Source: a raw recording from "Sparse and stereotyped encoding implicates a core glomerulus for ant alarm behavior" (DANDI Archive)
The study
The authors image odour-evoked calcium responses in the antennal lobe, the brain's first smell centre, of living clonal raider ants (Ooceraea biroi), using alarm pheromones, general odorants and a paraffin oil control. They ask how alarm pheromones are represented across glomeruli and how alike this is between individuals.

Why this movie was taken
It is one of many recordings, from the unilateral alarm pheromone set, made to compare odours and ants; it was not chosen for what it shows. A worker 97-104 days into adulthood (ObirOrco-QF2, 15xQUAS-GCaMP6s) received 48% 6-methyl-5-hepten-2-one from 2.3 to 7.3 s. GCaMP6s in olfactory sensory neuron axons brightens as calcium rises. Left: fluorescence, dim planes brightened. Right: largest dF/F among planes against the first two volumes, black 0% or less to white +150%; falls are not shown, and movement or depth drift can cause speckle, patches or bright edges. Two-photon maximum projection of 8 of 33 planes, 15 µm apart (35-140 µm deep), so depth is lost. Sideways movement was cancelled; bleaching was not corrected. 40 volumes, about 1.2 s apart, 0-47.18 s; 0.385 µm per pixel. Right lobe; up lateral, right anterior, though the picture may be rotated or mirrored.

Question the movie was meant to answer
Does fluorescence in the antennal lobe change around the odour, and if so where, when and for how long?

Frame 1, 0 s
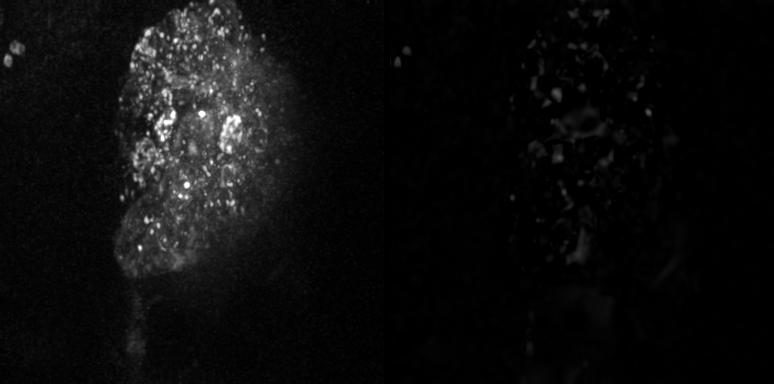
The ant's right antennal lobe is at rest here, about 2 s before odour arrives. Olfactory sensory neurons send their axons from the antenna into this lobe, where, as known from other work, axons from neurons sharing an odorant receptor generally converge on the same glomerulus; clonal raider ants have about 500 glomeruli. Receptors work with the co-receptor Orco, whose promoter drives GCaMP6s here, so the signal reports calcium in sensory axons and terminals rather than in the projection neurons and local interneurons they contact. Odour binding should depolarise the matching neurons, raise their firing and let calcium into their terminals. The experiment asks which glomeruli 6-methyl-5-hepten-2-one recruits, and for how long.

The axons already give an uneven resting signal: dense puncta, probably axonal swellings or GCaMP accumulations, and a few strongly labelled clusters, probably glomeruli, stand out from dimmer neuropil. Resting brightness mixes GCaMP amount, axon density and calcium, so it does not identify active glomeruli. This volume helps define the baseline, so the nearly dark dF/F map is expected; its faint central patch and specks can come from fluctuation or slight movement between the first two volumes, and cannot be an odour response.

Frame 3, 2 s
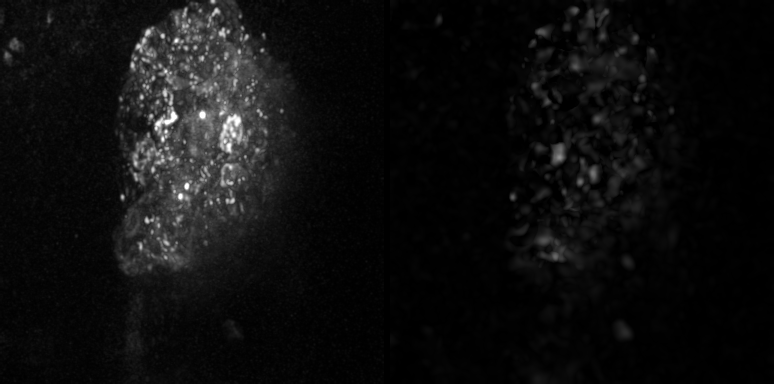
The sensory axons show no convincing odour response yet. This volume begins at about 2.4 s, just after odour onset at 2.3 s, but its planes are scanned over about 1.2 s, so only the later ones leave time for odour transport, receptor transduction and GCaMP6s's rise.

The dF/F map is more speckled across the lobe, with a few brighter central patches and another near the lobe's lower end, but the tissue has also shifted. Several labelled clusters change outline, the two small labelled bodies outside the lobe fade, and a faint body beyond its lower end becomes clearer. Together these suggest that the brain moved in depth, probably through muscle activity or haemolymph pulsation in the living ant, bringing different axonal swellings into each plane.

This is also the first volume outside the baseline, so some increase in mismatch is expected. An early calcium rise in one of the patches cannot be excluded; a glomerular response should stay in the same place and change smoothly, whatever the tissue's position.

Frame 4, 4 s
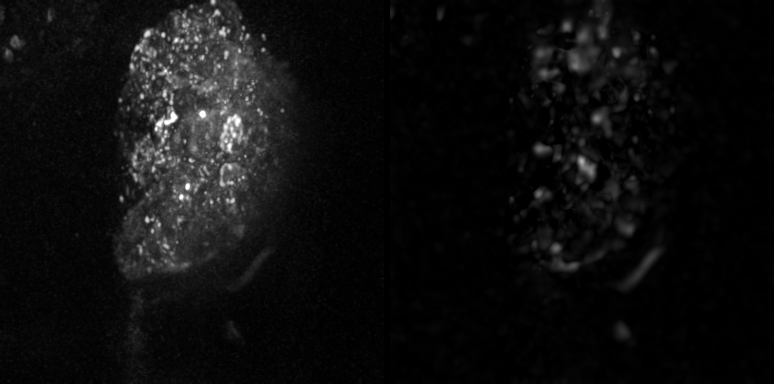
The ant's sensory axons may now be starting to respond, but movement still obscures it. This volume begins about 1.3 s after odour onset, long enough for transduction, spiking and GCaMP6s's rise. Three dF/F patches, one in the upper lobe and two near the middle, were faint at 2 s and are now brighter at nearly the same places, and the upper one has broadened. Their rounded, glomerulus-like size and growth are what calcium entering the terminals of one receptor type would produce, though they remain modest and are only candidates.

Other signals argue for caution. The brightest patch at 2 s has largely faded, and new ones appear elsewhere. Outside the lobe, a curved strand has come into view, and the lobe's lower rim is sharper, in the raw fluorescence as well as the map. Tissue moving in depth explains these better than synaptic calcium does. Persistence of the three patches through the odour would favour a response.

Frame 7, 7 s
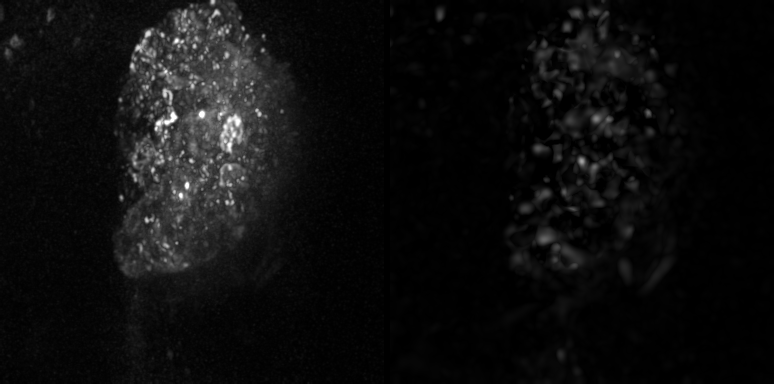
The sensory axons may hold a small, focal odour response, although nothing has spread or kept growing by about 7.3 s, as the pulse ends. The lower of the two middle patches behaves most like terminal calcium. It reached about 55% dF/F at 4 s, within 1.3 s of odour onset, with raw fluorescence rising too, and has declined through the pulse to about 30-45%. Receptor adaptation could give such an early peak. The upper-lobe patch also peaks at 4 s and then falls, less smoothly. The upper middle patch holds almost steady, which a lasting displacement would also produce.

Depth movement remains the better explanation for much of the rest. The strand outside the lobe fades at 7 s, and a patch near the lobe's lower end is strong at 5 s, drops at 6 s and returns at 7 s, too erratic for steady terminal calcium. The brain also shifted most in the first three volumes, around odour onset, so movement may have contributed to the candidates' rise.

A broad, diffuse increase in the upper anterior neuropil has been nearly flat since about 4 s, and raw fluorescence there changes by only a few percent. It could be weak calcium in several glomeruli, or deeper neuropil moving into the planes.

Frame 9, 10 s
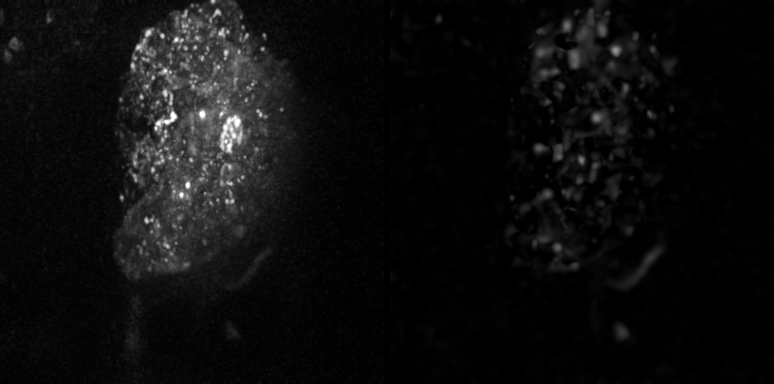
The sensory axons show one plausible calcium decay amid movement, in a volume beginning about 2.4 s after odour offset. The lower middle patch keeps fading, from about 30-45% at 7 s to 20-35% at 10 s. It falls whether the strand outside the lobe is faint, as at 8 s, or clear, as at 10 s, which suits terminals clearing calcium better than tissue rocking.

Elsewhere the brain's movement dominates. The curved strand and the small body beyond the lobe's lower end, both faint at 8 s, return abruptly in raw fluorescence at 10 s, while the patch near the lobe's lower end dims. Compact patches in the upper lobe strengthen in the same step, which points to a changed depth position, probably from muscle activity or haemolymph pulsation. The broad increase in the upper anterior neuropil becomes patchier, but its overall level does not fall, so it gives no sign of switching off with the odour.

The upper of the two middle patches persists almost unchanged; slow GCaMP6s decay could hold it briefly, but lasting depth displacement would look the same.

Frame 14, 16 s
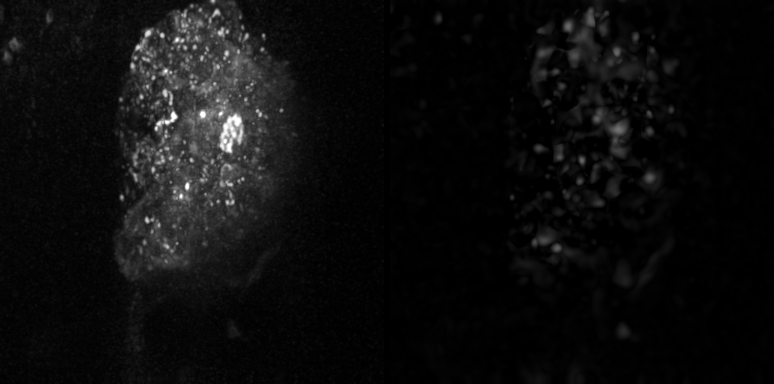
The sensory axons show a fading candidate response, overlaid by two movement-linked patterns. The lower middle patch continues down to about 10-25% by 16 s, as terminals clearing calcium would. From 11 to 13 s, compact patches in the upper lobe and posterior middle are brighter than at 10 s, then all weaken together by 15 s. That joint rise and abrupt fall fits a shift in depth better; the strand outside the lobe disappears at 11 s and returns, fainter, at 15 s. The upper patches are now strongest while the strand is absent, whereas at 10 s they strengthened as it returned, so they do not share one simple depth position.

As the strand returns, new patches appear around the strongly labelled central cluster, and a rounded one at the lobe's anterior side jumps within one volume from almost nothing to about 33% at 15 s and lasts through 16 s. Raw fluorescence there also rises by roughly a quarter. A late or spontaneous calcium event in one glomerulus is possible, but its onset coincides with movement. Starting about 7 s after offset makes a direct odour response less likely without excluding it. The long-lasting upper middle patch dims by about a third from 13 s but is still present.

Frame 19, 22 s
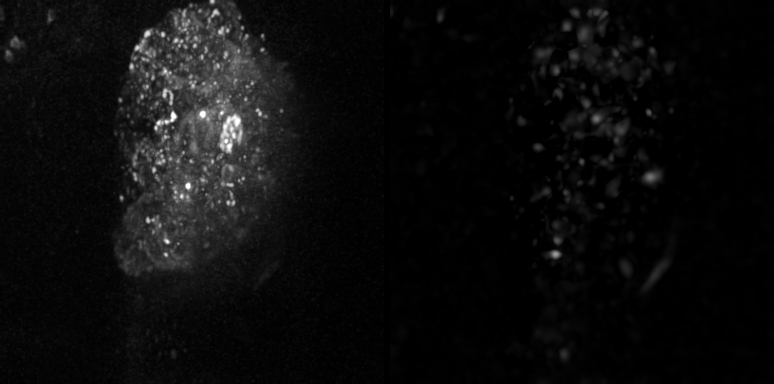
The brain's own movement still explains most of the change, but one anterior patch now looks more like calcium in sensory axons. From 16 s, the small body beyond the lobe's lower end appears, nearly vanishes, is clear again at 21 s and is lost at 22 s. The inner patch in the posterior middle does roughly the opposite through 21 s, strong at 17 and 19 s and weak at 16, 18 and 21 s. Terminals filled with GCaMP6s rarely brighten and clear this completely at each step, so the tissue is probably rocking in depth, driven by haemolymph pumping or muscle contractions. One volume per 1.2 s is too slow to tell the true rhythm.

At 21 and 22 s most patches dim together, to the lowest overall level since the odour began, while the lobe's resting structure looks more like its baseline again. The tissue has probably swung back toward its starting depth, which shows how much of the earlier map came from displacement.

The rounded anterior patch does not reset with the rest: it strengthens at 17 s and stays near 40% at 21 to 22 s. Late calcium in one glomerulus is therefore its better explanation, though its resting signal is dim and slight displacement could inflate it. Nothing here shows whether the odour caused it.

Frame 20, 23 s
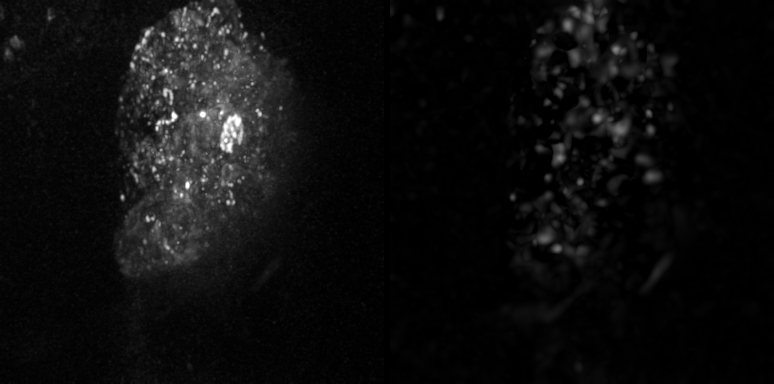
The ant's brain appears to have shifted in depth again, and this accounts for the widespread change better than sensory axons firing together. The dF/F map brightens across most of the lobe in one volume, undoing the dimming of 21 to 22 s, and the inner posterior middle patch returns. The small body beyond the lobe's lower end was already gone at 22 s, so its opposite pairing with that patch is not exact and more than two depths are probably involved. In the same step the lower lobe's patches brighten, and a faint band appears below the lobe in the dF/F map, outside the glomeruli, where synaptic calcium is an unlikely source.

Patches in the upper lobe and around the central cluster also strengthen. Spontaneous calcium in some terminals could contribute, but nearly 16 s after odour offset such an abrupt return of a direct odour response is unlikely. The rounded anterior patch moves the other way, dimming by about a fifth as the rest brightens. That fits terminals slowly clearing calcium, although it gains a neighbour that probably arrived with the movement.

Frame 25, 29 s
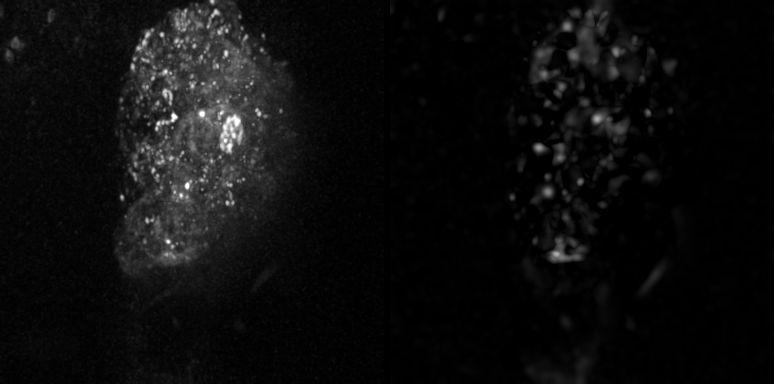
The sensory axons now show slower, patchy changes under the fast rocking, but nothing that looks like a return of the odour response. A compact patch beside the strongly labelled central cluster stays elevated from 24 to 29 s, and one in the posterior middle strengthens gradually, while the rounded anterior patch fades overall. Spontaneous firing could load some terminals with calcium, yet more than 16 s after odour offset, slow drift bringing in different axonal swellings is at least as likely.

Faster displacement is clear: the strand outside the lobe vanishes at 27 s and returns by 29 s. The posterior middle patch that earlier alternated with the body beyond the lower end now persists when a body appears there at 27 s, so my simple two-depth picture is incomplete.

At 29 s the lobe's lower rim brightens abruptly, also in raw fluorescence, as faint structures appear beyond it. That shared timing favours a new tissue position over calcium in rim glomeruli.

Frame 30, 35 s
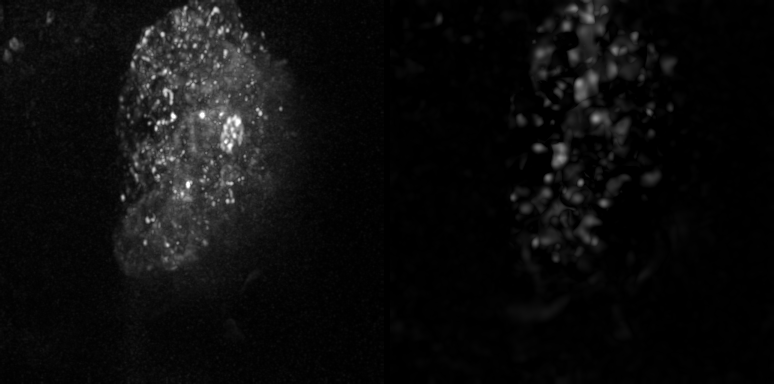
Two neighbouring patches of sensory terminals show what is probably a spontaneous calcium event, while the lobe keeps moving through the imaging planes. A compact patch between the upper lobe and the strongly labelled central cluster jumps from below 10% to about 65% dF/F within one volume at 31 s, with a clear rise in raw fluorescence. It holds until 34 s and is already lower at 35 s. A neighbour rises from 31 to 34 s to about 50%, making a close pair. A sudden start, a short plateau and little dependence on the strand outside the lobe fit calcium entering one or two glomeruli better than slow drift, though depth change is not ruled out. Beginning about 24 s after odour offset, it is unlikely to be a direct odour response.

Elsewhere movement dominates. The rim brightening of 29 s is almost gone one volume later, faster than GCaMP6s usually dims after a strong calcium load. The inner of two neighbouring patches in the posterior middle weakens at 30 and 33 s, when the curved strand outside the lobe is visible, and recovers at 31 s, when the strand is lost. The rounded anterior patch flares at 30 s and falls back over the next two volumes. Slow drift probably explains the lower lobe's increasing patchiness.

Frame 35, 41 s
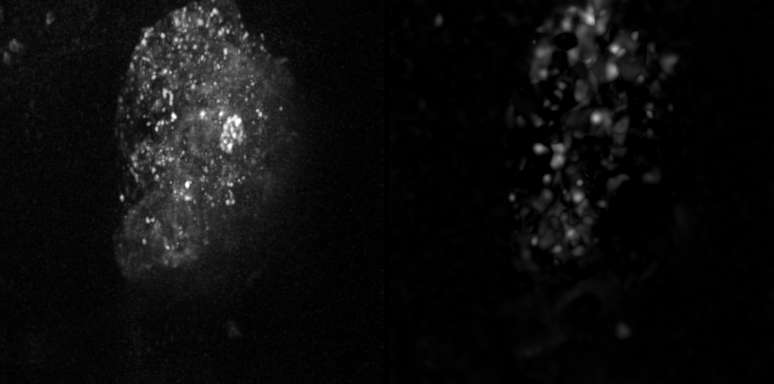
The close pair of sensory-terminal patches between upper lobe and central cluster is now decaying, about 34 s after odour offset, while the antennal lobe keeps rocking. The first of the pair falls from about 45% at 36 s to 25% at 41 s and its neighbour from about 40% to 25%, through several changes of tissue position. An abrupt rise at 31 s and this gradual fall are what a brief calcium load in terminals would give. Reversing drift is less likely, because the lobe's resting structure does not return toward its baseline.

At 41 s another patch, in the lower lobe, jumps from about 15% to 45% in one volume, also in raw fluorescence. It could be a further spontaneous event, but the lower lobe's other patches weaken and return with movement, so one volume cannot settle it.

The inner posterior middle patch drops at 36 s, stays weak until 39 s and recovers at 40 to 41 s. The body beyond the lobe's lower end disappears at 38 to 39 s, then reappears. Such linked changes inside and outside the neuropil fit tissue displacement, although the body is visible at 36 s too, so several positions are probably involved. The patch beside the central cluster persists but splits briefly at 38 s as the body vanishes, so its signal depends partly on tissue position.

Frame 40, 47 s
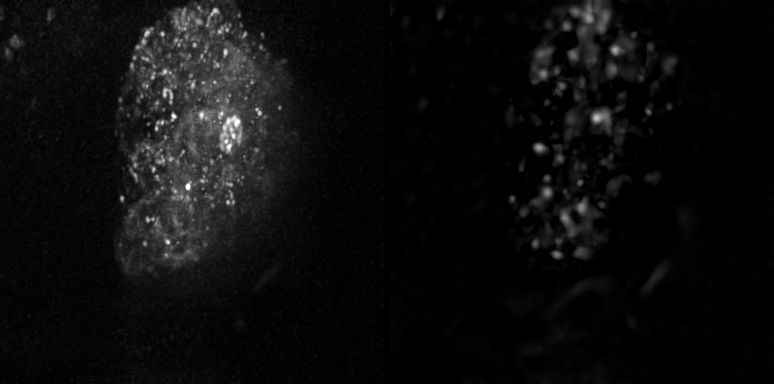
The sensory axons end the recording without a coordinated calcium event, about 40 s after odour offset, while the brain still rocks. The strand outside the lobe is clear at 42, 45 and 47 s and fainter at 44 and 46 s, and the outer posterior middle patch is also strongest at 42 and 47 s. Its inner neighbour drops at 42 s and does not recover, and many of the lower lobe's patches rearrange from step to step, as shifting axonal swellings would. The lower-lobe patch that appeared at 41 s fluctuates but stays at about 35-45%, so a late calcium event there remains possible. The pair between upper lobe and central cluster has nearly faded on one side and weakened on the other.

The patch beside the central cluster persists in every position, strongest at 42 and 47 s. It has been present since about 4 s, yet raw fluorescence there has not risen with it, so lasting displacement explains it better than sustained firing.

Overall, this ant shows no broad response to 6-methyl-5-hepten-2-one here. The best candidate for a focal one is the lower middle patch, which peaked at 4 s, faded steadily and was almost gone by 24 s. Other small responses could be hidden by movement or lie between the widely spaced planes.

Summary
Odorant binding should depolarise olfactory sensory neurons, whose Orco-dependent firing brings calcium into their terminals in the antennal lobe, where GCaMP6s reports it. At 0 s the ant's sensory axons gave an uneven resting signal of puncta and a few strongly labelled clusters. During the odour (2.3-7.3 s), small patches rose in the upper and middle lobe. The lower middle patch peaked at about 55% dF/F at 4 s, then faded smoothly and was almost gone by 24 s; part of the upper patch behaved similarly. Many other patches came and went with bodies and a strand outside the lobe, and most dimmed together at 21-22 s as the lobe came closer to its starting depth. The brain was therefore probably rocking in depth, on top of slower drift. A few terminals also brightened abruptly and decayed slowly long after the odour: an anterior patch from 15 s and a close pair from 31 s.

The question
This movie answers the question only partly. Fluorescence did change around the odour. The best candidate response is focal: the lower middle patch, and less surely part of the upper one, rose by 4 s and fell over the next 10-20 s. The lower middle patch fell smoothly through the rocking. In this ant's recording with 4-methyl-3-heptanone, the matching places stay dark; in its other recording with the same odour, the upper place rises and decays, while the lower middle match is weaker and uncertain. Because the brain shifted most in the first three volumes, I hold this with moderate confidence at best. The broad upper anterior increase did not end with the odour, so it is not a good candidate. A strong, widespread activation is unlikely in the sampled planes. Weak or brief responses could be missed, because planes are 15 µm apart and the tissue moved.

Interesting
1. The close pair jumped to about 65% and 50% between 31 and 34 s and decayed over roughly 10 s, with no odour given for 24 s. The anterior patch did much the same from 15 s, and was spared when the map dimmed at 21-22 s. Spontaneous firing is likely for the pair; for the anterior patch a delayed odour response is also possible. Denser planes, a calcium-insensitive red marker and paraffin oil trials would test both.

2. The posterior clusters, strong at 0 s, lost a third to a half of their fluorescence by 47 s, while the central cluster lost less than a tenth. Drift is most likely, but reduced firing or uneven bleaching is possible, and the map hides falls. I am sure of the dimming, not its cause; odour-free recordings with depth correction would help.

3. The patch beside the central cluster was present from 4 s to the end. In this ant's other recording with the same odour, a patch at the matching place also persisted, but almost vanished for one volume along with most of the map, so displacement is its likely source. The rocking itself may follow haemolymph pumping or muscle contraction, which is a guess. Fast single-plane imaging with video of the heart, antennae and mouthparts could identify it.

